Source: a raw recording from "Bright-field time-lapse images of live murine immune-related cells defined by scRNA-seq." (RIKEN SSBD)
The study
The depositors filmed single live mouse cells, isolated each with an automated cell picker and profiled it by single-cell RNA sequencing, which gave its type. One set covers three cell lines (T cell, leukemia, hematopoietic progenitor); the other covers primary blood CD4+ T, CD8+ T and B cells.

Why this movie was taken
It is one of many recordings pairing a cell's appearance over time with its sequencing-defined type; it was not chosen for any event. This cell was assigned to the leukemia line; the three lines were apparently imaged as a mixture (inferred from the file name). No treatment, stimulus or control is recorded; medium, temperature and substrate are unknown. Greyscale transmitted light, one focal plane, Nikon Ti2-E, 20x objective. Brightness is optical contrast and depends on focus; there is no fluorescent marker. Single panel, 30 frames, 1 min apart, 0 to 29 min. The field is a 32 x 32 µm crop, enlarged 4x from 100 x 100 px (0.08 µm per pixel as shown), with fixed contrast and no frames dropped or averaged. The crop appears re-centred on the cell in each frame, so travel across the dish cannot be read.

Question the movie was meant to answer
What do the outline, surface and internal texture of a cell of this type look like over half an hour, and do they change?

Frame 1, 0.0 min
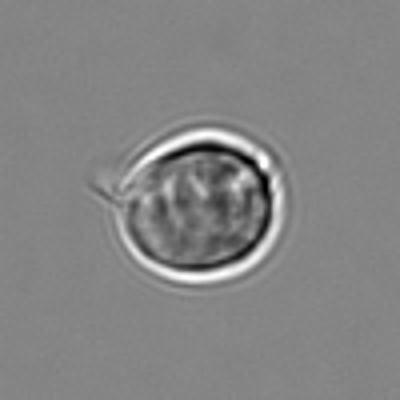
This is a single mouse leukemia cell, a transformed blood cell that normally lives unattached. In such cells a thin actomyosin cortex under the plasma membrane carries tension and rounds the cell, while local actin assembly or weakening of the cortex lets it push out ruffles, filopodia, blebs or a trailing tail. In leukemic blasts generally, a large nucleus fills most of the volume, leaving a narrow rim of cytoplasm with mitochondria and vesicles. The recording asks how stable the outline, surface and interior are over half an hour, in a cell whose identity comes from its RNA; no stimulus is recorded, and what the cell rests on is unknown.

At the start the cell is intact and highly refractile, about 12–13 µm across, with a smooth, sharp boundary around most of its circumference, as expected for a tense cortex and a sealed membrane. It is not fully round, however: one side tapers to a point, from which a thin process of roughly 2–3 µm extends, so the cell already looks polarized. The process could be a retraction fibre or uropod-like tail, a filopodium, or adhering debris; one frame cannot say. A small refractile spot on the opposite shoulder may be a tiny surface protrusion. The mottled interior probably mixes chromatin and organelles, with no distinct nuclear border, and I see no large blebs or cleavage furrow.

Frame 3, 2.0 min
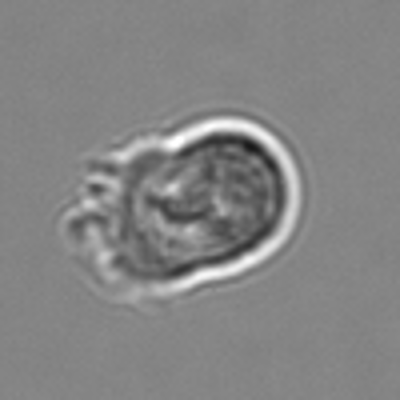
The cell breaks its near-round shape and concentrates its surface activity at one pole. By 1 min the tapered side has rounded up, the process has shortened to a small tuft, and a faint, thin veil lies outside the main body beside it. By 2 min that same side carries irregular folds and finger-like projections extending about 5 µm, and the cell is elongated, with slight waisting, while the opposite pole stays smooth and rounded.

Such rapid, folded outgrowth fits membrane ruffling driven by branched actin assembly, with cortical tension probably holding the rest smooth. Blebs could contribute, but the ragged, folded edge fits ruffles better than smooth domes. This weakens my idea of a passive tail or debris: the process marked a site that became active. Against the faint fixed texture of the background the body stays put in the first minute, then shifts about 2 µm toward the ruffled side, a first hint that this pole is a front.

A curved cleft now visible inside could be a nuclear fold or organelle boundary, though focus may have shifted.

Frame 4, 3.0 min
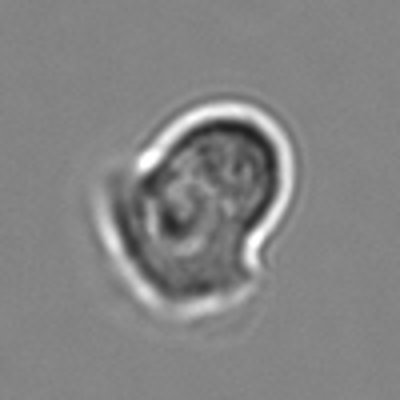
The leukemia cell replaces its scattered folds with one broad, smooth-fronted protrusion, so the active pole has reorganised within a minute. The finger-like projections are gone. In their place a lobe bounded by a gently curved edge flares wider than its base, ending in an abrupt step on one flank and a deep notch on the other. The opposite pole stays rounded and taut.

Much of the lobe is evenly grey and lacks the mottling of the body, so organelles seem largely excluded. This fits a lamellipodium-like sheet or pseudopod filled by branched actin, with ruffles merging or being resorbed into it. A large bleb filled by cytoplasmic flow is possible, but the broad, flared front fits it less well. The notch may reflect cortical contraction at the neck or simply the sheet overhanging the body.

The protrusion axis has also swung, through steering or whole-cell rotation. Relative to the fixed background the cell shifts about 3 µm toward the lobe's side, which favours a leading edge over a ruffling rear, although much of this shift is the growth of the lobe itself. The internal cleft now appears as a compact cup near the lobe, perhaps the same structure turned or refocused.

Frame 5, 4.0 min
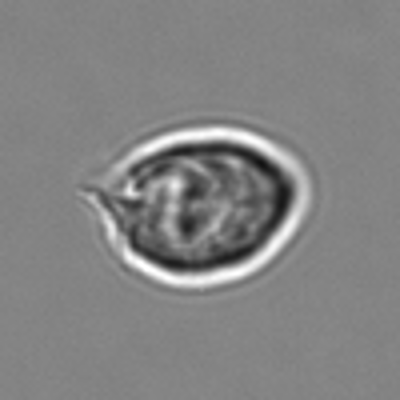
The leukemia cell surges forward and loses its broad lobe in the same minute. Relative to the fixed background the body moves about 8.5 µm, out past one flank of the place where the lobe stood, and it becomes a compact, taut oval of about 16 by 13 µm including its bright rim. The notch and step are gone. Only a thin, pointed flap remains, reaching about 3–4 µm beyond the body with a small refractile fold at its base, and it points almost exactly along the direction of travel.

The lobe was therefore not simply withdrawn: the body probably flowed into part of it as cortical actomyosin pulled up the rear, while the other part was resorbed, leaving the flap at the new front. Being carried by a current could also shift the cell, but would not be expected to line up with its own protrusion. This strengthens my leading-edge reading, and a speed near 8 µm per minute is in the range of fast amoeboid leukocytes.

The interior again looks mottled throughout. A V-shaped boundary around dark patches replaces the cup, perhaps the same nuclear fold or organelle cluster turned as the body changed shape.

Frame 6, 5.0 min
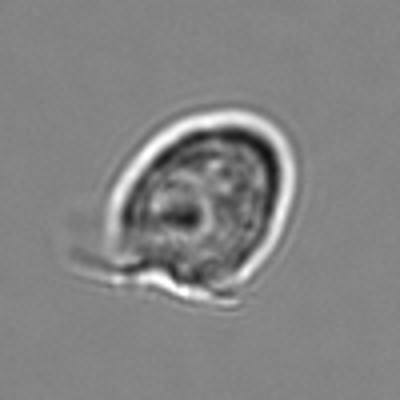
The leukemia cell slips back and rebuilds a wide protrusive face on another side within a minute. Relative to the fixed background the body returns about 5 µm, away from the flap that led it at 4 min, so that advance did not hold. A thin, uneven sheet about 14 µm across now caps one side of the body, overhanging one flank by roughly 3 µm beside a faint, out-of-focus veil. The opposite side remains a smooth dome, so the cell is still polarized, with cortical tension probably shaping the dome and branched actin probably extending the sheet.

The sheet shows as a narrow, high-contrast line, as a lamella seen nearly edge-on would. It may be newly grown, or part of the 3 min lobe may have persisted and turned into view. The backward slip could mean that the front had little grip while the rear still held, or that a current moved the cell; the frames cannot separate these. The protruding axis has swung again, so steering and rolling both remain possible.

A curved boundary around one dark patch again lies toward the active side, as at 3 min. It may be a persistent nuclear indentation or organelle cluster, but its identity is unproven.

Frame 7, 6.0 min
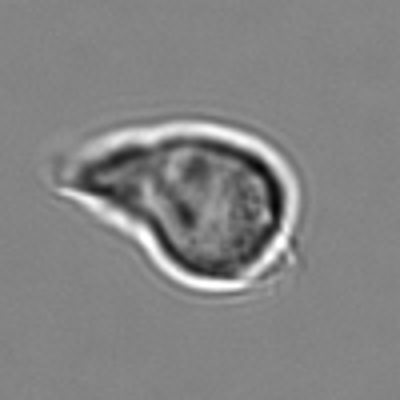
The leukemia cell changes from a dome capped by a thin sheet into a teardrop about 19–21 µm long, sending out a tapered extension of roughly 6–7 µm at its front. One flank curves inward at its base, and the extension has the strong, continuous rim of the main body, so it is probably thick and cytoplasm-filled rather than a bare lamella. It arises on the side where the sheet overhung at 5 min, so cytoplasm may have flowed into that region, with cortical actomyosin narrowing the neck.

The outline resembles the "hand-mirror" shape described in some lymphoid leukemia cells. Relative to the fixed background the body advances about 8 µm in this minute, within about 25° of the taper, so the taper behaves as a leading pseudopod rather than a trailing uropod. The far pole is no longer entirely smooth: a flattened stretch carries a small tuft and thin flap, which, lying at the rear, are probably remnants of the sheet's other end being drawn along.

Two dark patches, one elongated, replace the single cupped one, consistent with internal contents deforming or turning.

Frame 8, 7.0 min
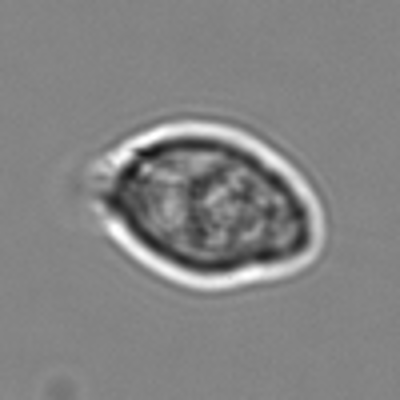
The leukemia cell pours its body forward into the taper and becomes a lemon shape about 17–20 µm long. Relative to the fixed background it advances about 14 µm in this minute, almost exactly along the taper, and the body now lies beyond the place where the taper's tip was at 6 min. The thick neck has merged into the body because the body has moved into it, leaving a short tuft of fine projections at the front with a faint blur beyond them, so part of the new front may tilt out of focus.

The blunt bulge at the opposite pole is therefore the trailing end, not a new advance. It forms near the tuft and flap seen there at 6 min, which are now gone, and a shallow dip on one flank marks its base, as if cortical contraction were squeezing the rear. A barely visible strand leads away behind it, which could be membrane left on the substrate.

The two dark patches give way to coarse granules and short rods toward the trailing bulge and a smoother region toward the front. These may be organelles, perhaps including mitochondria, beside the nucleus, but refocusing could contribute.

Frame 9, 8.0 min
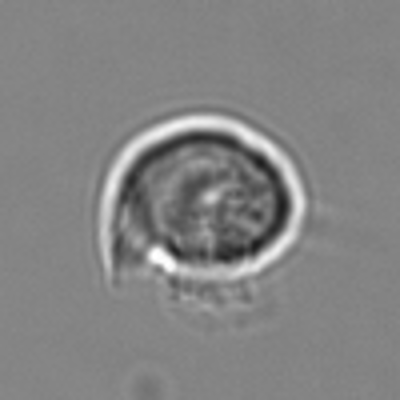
The leukemia cell keeps advancing while it rounds up and shifts its surface activity to one flank of the front. The trailing bulge shrinks into a blunt shoulder with a shallow dent, consistent with cortical tension drawing the rear into the body. The frontal tuft is replaced by a thin flap, about 3 µm wide and organelle-poor, running along the side of the body to a point. A refractile fold marks where it meets the body, and beside it a ragged veil reaches about 4 µm outward. These look like actin-rich ruffles, some lying out of focus.

Coarse granules remain on the former bulge side, now the rear, so this internal asymmetry probably reflects real front–rear organisation rather than focus alone.

A blurred background spot shifts about 7 µm relative to the cell, and the faint texture of the whole background shifts by the same amount, so the cell, not a drifting particle, moved. It travelled about 7 µm toward the flap side. A faint strand now trails from the opposite side and could be a retraction fibre.

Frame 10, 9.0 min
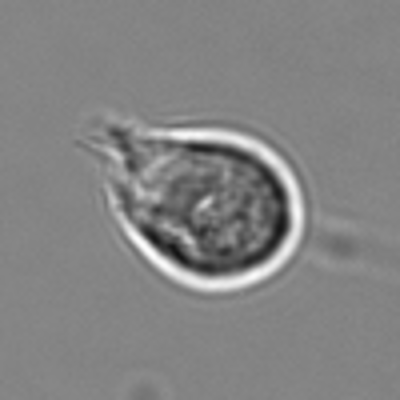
The leukemia cell stalls, gathers its surface activity from the flank back to one pole and becomes a teardrop about 19 µm long including its projections. The flap, its refractile fold and the ragged veil are gone. That flank is now smooth, while the tapered pole frays into thin folds and spikes reaching about 4 µm, with no continuous rim closing the tip. This fits actin-rich ruffles and filopodia, unlike the thick-rimmed taper at 6 min. The shoulder dent has also rounded out, probably under cortical tension. Relative to the fixed background the cell moves only about 1 µm.

A blurred strand extends at least 7 µm from the rounded pole and lies along the same background line as the fainter strand at 8 min. It points back toward the region the cell left after 6 min. It is thus probably a trailing tether or retraction fibre fixed behind the cell, which makes the frayed pole the front; a piece of debris picked up there is less likely. A held rear could help explain the stall, although nothing here measures tension.

Coarse granules still fill the rounded rear, and a central bright slit persists, possibly a nuclear cleft. This internal order outlasts the surface remodelling.

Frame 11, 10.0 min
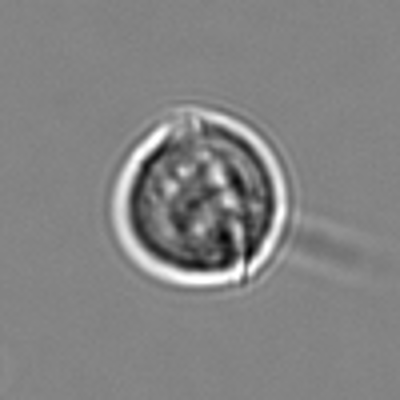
The leukemia cell reverses, sliding back about 13 µm along its trailing strand, and gives up its teardrop form for a nearly circular profile about 14 µm across. The former rear now leads. The strand still lies on the same background line as before, so the cell has moved along it rather than dragged it. This is what a cell would do if its front lost hold while its rear stayed tethered: the tether's tension, probably helped by cortical contraction, would draw the body back and round it up. Active crawling back along the fibre, or a current, could look similar.

The frayed pole's actin folds have collapsed, leaving only a small tuft where the rim is interrupted. Coarse refractile spots and a curved line appear across the body, and the line continues into a sharp, thin feature crossing the rim opposite the tuft. These could be membrane folds or a thin process lying over the cell, although some spots may be vesicles. Rounding therefore need not mean that surface activity stopped, and some turning during the slide is possible.

The granule-rich side and central slit are no longer recognisable, so my claim that this internal order persists is weakened.

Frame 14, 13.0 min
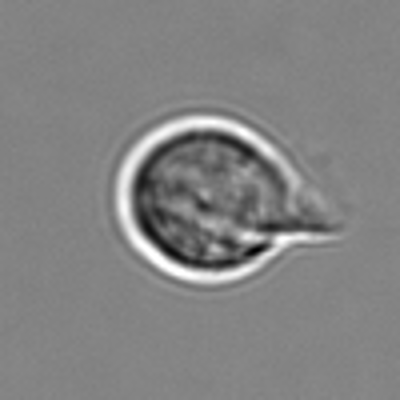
The leukemia cell finishes its backward slide, keeps its surface active, and ends as a teardrop again. Relative to the fixed background it moves about 9.5, then 6.5, then 3.5 µm per minute, slowing steadily, and by 13 min lies within about 3 µm of where it was at the start of the recording. The blurred strand is absent from 11 min onward, when the body has reached most of the place where it ran, so it was probably reeled in or covered. The slowing return fits tension being spent in a tether, though active crawling remains possible.

At 11 min a spike crosses the rim and joins a line of refractile folds running across the body to a tuft on the opposite flank. At 12 min a band spans a nearly round body, notching one rim and projecting about 4 µm from the other. By 13 min a tapered pole reaches roughly 5 µm, with a sharp fold running back over the body and a pale, organelle-poor web beside it. This fits an actin-supported ridge or sheet draped over a tense, rounded cortex. The protruding axis swings by about a quarter turn between 11 and 12 min, through rolling or regrowth, and then points within about 40° of the direction of travel.

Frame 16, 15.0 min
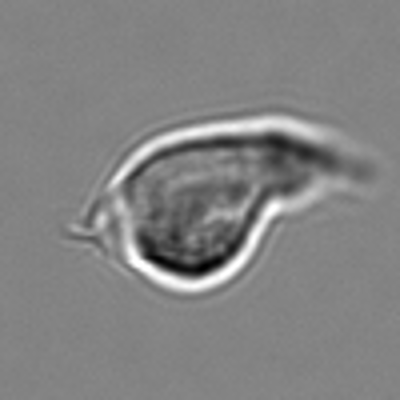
The leukemia cell passes through another rounded phase, then stretches into its longest form so far, with different protrusions at opposite poles. At 14 min the body is about 13 µm across, with a refractile crease running inward from a notch in the rim and a bright tuft on the opposite side. By 15 min it spans about 25 µm. One pole forms a thick, strongly rimmed arm about 8 µm long, bent at a concave neck; the other carries a thin, organelle-poor web ending in a spike.

The arm is probably filled by cytoplasm squeezed out by cortical contraction, while actin sheets and bundles probably support the web. Its blurred tip suggests that it tilts out of focus, so an end-on view could have hidden some length at 14 min, but rolling alone is a less likely explanation for so large a change. Relative to the fixed background both ends reach outward by about 5 µm, while the body shifts only about 4 µm, across the long axis, so neither pole yet wins. The thick, hand-mirror-like form of 6 min thus recurs, now with a clear ruffled counter-pole. Because the earlier arm led the cell forward, this one is more likely a pseudopod than a uropod.

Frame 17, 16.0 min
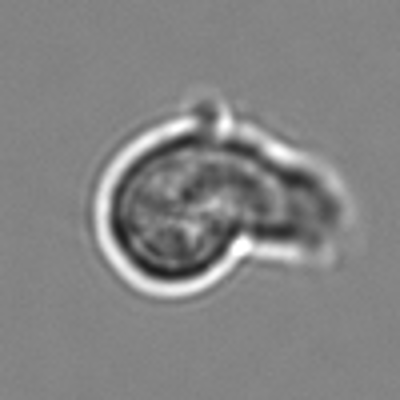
The leukemia cell advances into its thick arm, so the arm is the front. Relative to the fixed background the body moves about 8.5 µm, almost exactly along the arm, and the arm's tip pushes on by about 7 µm. The arm looks shorter and blunter because the body is filling it from behind: the tapered, blurred tip of 15 min is now a broad stub about 6–7 µm wide, and total length falls from about 25 to 21–22 µm. Cortical actomyosin probably rounds the rear and drives cytoplasm forward; some tilt could add to the change. A sharp notch on one side of the neck and a shallow dip on the other suggest local constriction, though a bend would also crease one side.

The web and spike at the opposite pole are gone, leaving a smooth dome. They now lie at the rear, so they were probably a trailing web that has been drawn in. A knob of 2–3 µm now interrupts the rim on one flank. It may be a bleb, a new ruffle or the web's remnant rolled into profile.

A curved internal boundary now bulges into the arm's base. It could be a nuclear lobe entering the neck, but without a nuclear marker this is a guess.

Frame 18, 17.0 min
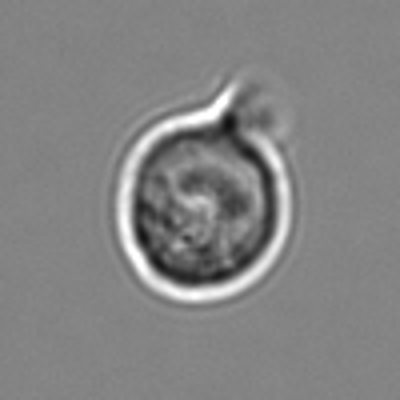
The leukemia cell changes course: it withdraws its thick arm within a minute and moves toward the small protrusion that had appeared on its flank. Relative to the fixed background the body travels about 8 µm, almost straight toward this new active site and nearly at right angles to the arm. It is now rounded, about 14 by 15 µm, with no notch or neck where the arm stood. The body looks slightly broader than at 16 min, as expected if actomyosin contraction drove the arm's cytoplasm back into it.

Close to the earlier knob, a sharp spike of about 3 µm now borders a faint, organelle-poor veil about 4 µm across, with a gap in the rim at its base. The knob was therefore probably a ruffle that spread into an actin-rich sheet and became the front, winning over the arm; a thin bleb could look similar. The arm's remnant rolled to this side is less likely, because the body moved toward the knob's own direction.

A dark, curved patch still lies beside a bright cleft, now more compact and wholly inside the body. This fits a nuclear lobe drawn back from the arm's base, without proving it. Coarse granules gather on the side away from the veil.

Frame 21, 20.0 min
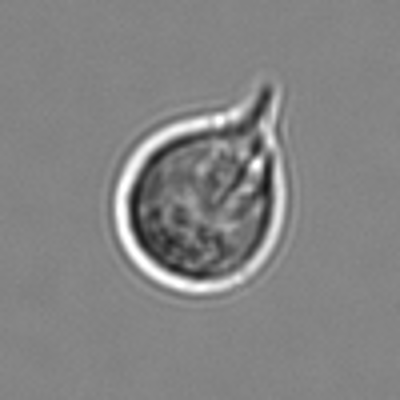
The leukemia cell follows its active pole, then stops. Relative to the fixed background it moves about 8 µm toward the spike and veil by 18 min, another 3.5 µm by 19 min, still broadly toward the active side, and only about 1 µm by 20 min. The active pole is therefore the front. Throughout, the cell remodels the protrusion on this side instead of moving it around the body. At 18 min the veil broadens into a ruffled front on a flattened face about 7 µm wide, with a faint outer sheet. By 19 min the body is nearly circular, with a finger about 3 µm long near one margin of that face and a small refractile knot near the other, then it draws into a teardrop about 19 µm long with a narrow beak. A sharp fold runs from the beak back over the body, as at 13 min.

This fits branched-actin sheets collapsing and regrowing at a lasting site, with cortical tension rounding the rest. Folds turning into view could explain some of the change.

Coarse granules stay mainly opposite the active pole throughout, at the cell's rear. This partly restores the internal polarity I doubted at 10 min and argues against large rolls here. The curved dark patch fades after 18 min, so the nuclear-lobe reading gains no support.

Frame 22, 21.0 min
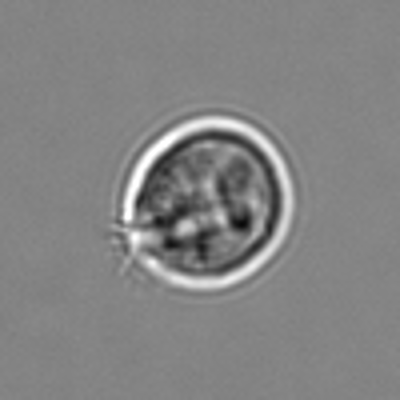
The leukemia cell loses its beak within a minute and rounds to a nearly circular body about 14 µm across, with a small tuft of fine spikes, 1–2 µm long, now on almost the opposite side. The rim is interrupted at the tuft, and a band of refractile and dark patches runs from it into the body outline, much as the sharp fold ran back from the beak.

Actin disassembly and cortical contraction probably withdrew the beak while short filopodia or ruffles formed elsewhere. Alternatively, the whole cell turned, carrying the shrunken beak and its fold round together. The body stays within about 1 µm of its place on the background; rolling over the dish through nearly half a turn would carry a cell of this size some 20 µm, so only spinning on the spot could do this. The interior allows some turning: the coarse granules no longer fill the side they occupied at 20 min, where the tuft now sits, and a dark, hooked patch has appeared away from it. My lasting active site and stable internal polarity therefore hold at most for 18–20 min.

The hooked patch resembles the curved one last seen around 18 min, but a nuclear lobe remains a guess.

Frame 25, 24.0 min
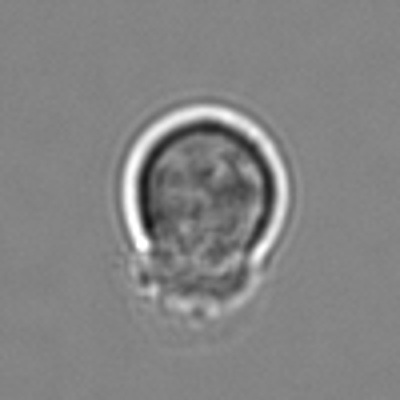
The leukemia cell builds a broad ruffled front from what had been a small tuft, but does not travel: relative to the fixed background it shifts no more than about 0.5 µm in any of these minutes. At 22 min the fine spikes give way to a short, dark spike, and a second thin process crosses the rim well round toward the opposite side but is gone by 23 min. The body then becomes oval with one small frayed tuft, and within the last minute that pole opens into a ragged lobe about 10 µm wide and 5 µm long.

The strong rim stops at the lobe's base, so the lobe is probably thin and driven by branched actin, while cortical tension holds the remaining dome smooth. Mottling near the base suggests that some cytoplasm entered too. A bleb would be expected to look smoother. Without displacement, the lobe seems to find no grip on the substrate.

The active site shifts stepwise in one sense by roughly a sixth of a turn over the three minutes. A dark patch resembling the hooked one lies in nearly its old position at 23 min, weakly favouring steering over whole-cell turning, though the interior is too changeable to settle this.

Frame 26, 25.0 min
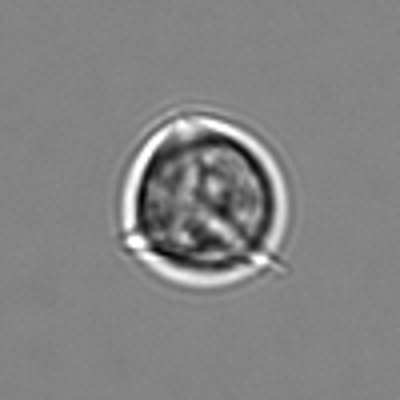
The leukemia cell withdraws its ragged lobe within a minute and closes a smooth, strong rim across the former opening, becoming a rounded body about 13–14 µm across. Its branched-actin network probably disassembled while cortical tension restored the curve.

Two refractile knots now sit almost exactly where the lobe's two edges met the body at 24 min, and one carries a spike about 2 µm long. They are probably remnants of the lobe's margins, gathered into folds or actin bundles. Their matching positions favour collapse in place over a large roll, though a small tilt is possible. A refractile band runs inward from the spiked knot, as folds did at 13 and 20 min, so part of the sheet may be draped over the body.

On the previously smooth dome, the rim is now flattened and interrupted by a small refractile patch. This could be a new fold or local cortical weakening, so activity again extends beyond one pole. The interior looks coarser, but overlying folds or focus could explain that.

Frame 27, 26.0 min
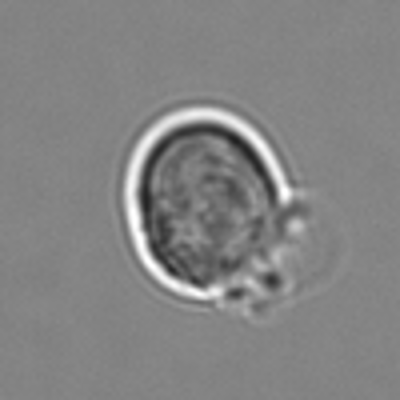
The leukemia cell reopens a broad ruffled front within a minute, centred on the knot that carried the spike at 25 min, so that remnant may have marked a site ready to regrow. The strong rim stops abruptly at both ends of a gap about 9–10 µm wide. Refractile and dark knots line the gap, and beyond them a very faint veil with a rounded edge reaches about 5–6 µm out. Branched actin probably drives this thin, organelle-poor sheet from a folded base; the smooth arc could also be a bleb, or a sheet lying partly out of focus. The body shifts less than 2 µm against the fixed background, so this front gives little advance.

The rest of the cell becomes a smooth oval of about 13 by 15 µm, probably under cortical tension. The second knot is reduced to at most a slight kink in the rim, and the dome patch is gone, so that activity was brief or has turned out of view.

The interior is now finely mottled, without the refractile band. This supports reading the coarse texture at 25 min largely as overlying folds, though refocusing could contribute.

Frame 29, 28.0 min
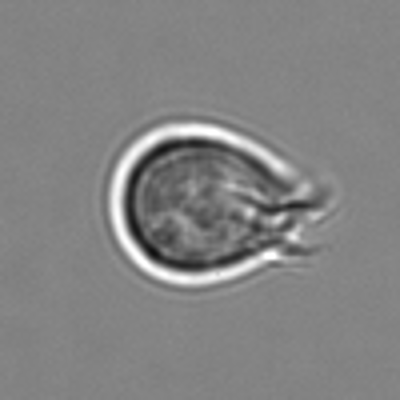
The leukemia cell first collapses its broad front, then draws the same side into a frayed, tapered pole. At 27 min the faint sheet is gone, the body is nearly circular at about 14 µm, and a continuous refractile band runs across it from a short projection to a bright knob notching the opposite rim. By 28 min the knob and most of the band have vanished, and the cell is a teardrop about 18 µm long, its open pole carrying folds and spikes that reach 4–5 µm.

The sheet probably folded back over the tense body as a ridge, then opened outward again or was replaced by new actin bundles and ruffles. A deep surface crease could look similar; a cleavage furrow is unlikely because the band is so brief. The active pole swings by only about a tenth of a turn, favouring remodelling at one lasting site, with modest steering or tilt. The smooth arc at 26 min leaves no rounded dome, but a retracted bleb remains possible.

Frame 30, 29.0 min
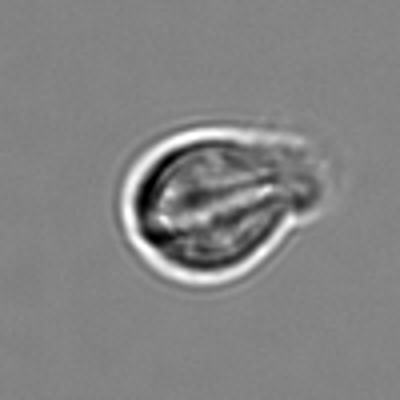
The leukemia cell gathers its frayed pole into a blunter, wider end and again carries a long ridge or crease across its body. The separate spikes of 28 min give way to a rounded knob set off by a notch on one flank and a ragged, interrupted rim on the other. Paired refractile and dark bands run from this pole for about 10 µm to the opposite side, where the rim is slightly flattened beside a dark patch.

The band's return within two minutes, joined to the active pole, supports a sheet that repeatedly folds over the body and reopens, probably by actin remodelling under cortical tension. The flattened far rim also allows a cortical groove, and slight rolling could bring either into view.

The active pole has crept round by about a sixth of a turn since 26 min, and by nearly half a turn in the same sense since 21 min, so it is a slowly steering front, or the cell slowly spins, rather than a fixed site. Over the half hour the cell keeps an intact boundary and shows no division. Relative to the fixed background it travelled repeatedly until 19 min, mostly toward its own protrusions, then stayed within about 3 µm while ruffling just as vigorously.

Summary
This leukemia cell appears to balance two systems: cortical actomyosin tension that rounds the body, and local actin assembly that pushes out thin sheets, folds and spikes. Neither was labelled, so both are inferred from shape. Read against the faint fixed texture of the background, the cell first travels and then stays put. It ruffled (2 min), formed a lobe (3 min), surged about 8 µm (4 min) and slipped back 5 µm (5 min). A thick arm then led a run of about 30 µm (5–8 min), leaving a strand behind. After a stall (9 min) the cell slid about 30 µm back along that strand, rounded and with folds across it, to near its starting place (10–13 min). A second thick arm at 15 min, when the cell reached about 25 µm, led it forward by 16 min; a flank ruffle then took over and turned the course (17–19 min). From 19 to 29 min the cell kept ruffling but stayed within about 3 µm, while its active pole swung to almost the opposite side between 20 and 21 min and then crept round by nearly half a turn. The boundary stayed intact, and I saw no division.

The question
The movie answers this partly. For outline and surface the answer is clear: both change from minute to minute, between a smooth, rounded body about 13–15 µm across and teardrop, armed or ruffled forms (compare 0, 6, 13, 21 and 29 min). Much of the rim usually remains smooth while activity concentrates at one or two sites. The interior is mottled, with granules, dark patches and clefts that rearrange; granules often lie at the rear (7–9, 17–20 min), but overlying folds, turning and focus prevent a firm reading of nucleus or organelles. This activity is not shared by every cell of the line: two other recordings of it kept compact outlines never longer than about 15 µm. Re-centring hides travel in the cell's own position but not in the background, so the changes can be tied to movement. Most larger steps (12 of 16) point within 40° of the active pole, which favours crawling over drift in the medium, without excluding a part played by currents.

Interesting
1. The thick arm, resembling the hand-mirror shape described in some lymphoid leukemias, is a front: the body flows into it within a minute (6–7, 15–16 min). Confidence in the direction is good, in the mechanism moderate. Myosin and uropod markers, and myosin inhibition, would test whether rear contraction fills it.

2. The strand behind the cell lies on one background line at 8, 9 and 10 min, and the cell returns along it in shrinking steps of about 13, 9.5, 6.5 and 3.5 µm per minute. This suggests a tethered rear pulling back a cell whose front lost hold. Confidence in the geometry is good, in elastic recoil low, because crawling back or a current could contribute. A membrane label, cutting the strand, and faster imaging would test it.

3. A long fold or crease repeatedly joins the active pole to the body (11–13, 20, 21, 25, 27, 29 min). It could be an actin-supported sheet folding over the cell, or a cortical groove. Neutrophil-like HL-60 cells build pseudopods from free-standing actin sheets that can combine into rosettes (PMC5614560). I am moderately confident that the fold recurs, less so about its nature. Fast three-dimensional imaging of membrane and F-actin, with and without Arp2/3 inhibition, would test this.

4. Ruffled fronts at 24 and 26 min give almost no advance, and the second opens at a spiked knot left by the first (25 min). This suggests protrusion without grip, perhaps with short-term memory of the site; the regrowth is one event, so confidence is low. Imaging adhesions and active Rac every few seconds could test it.

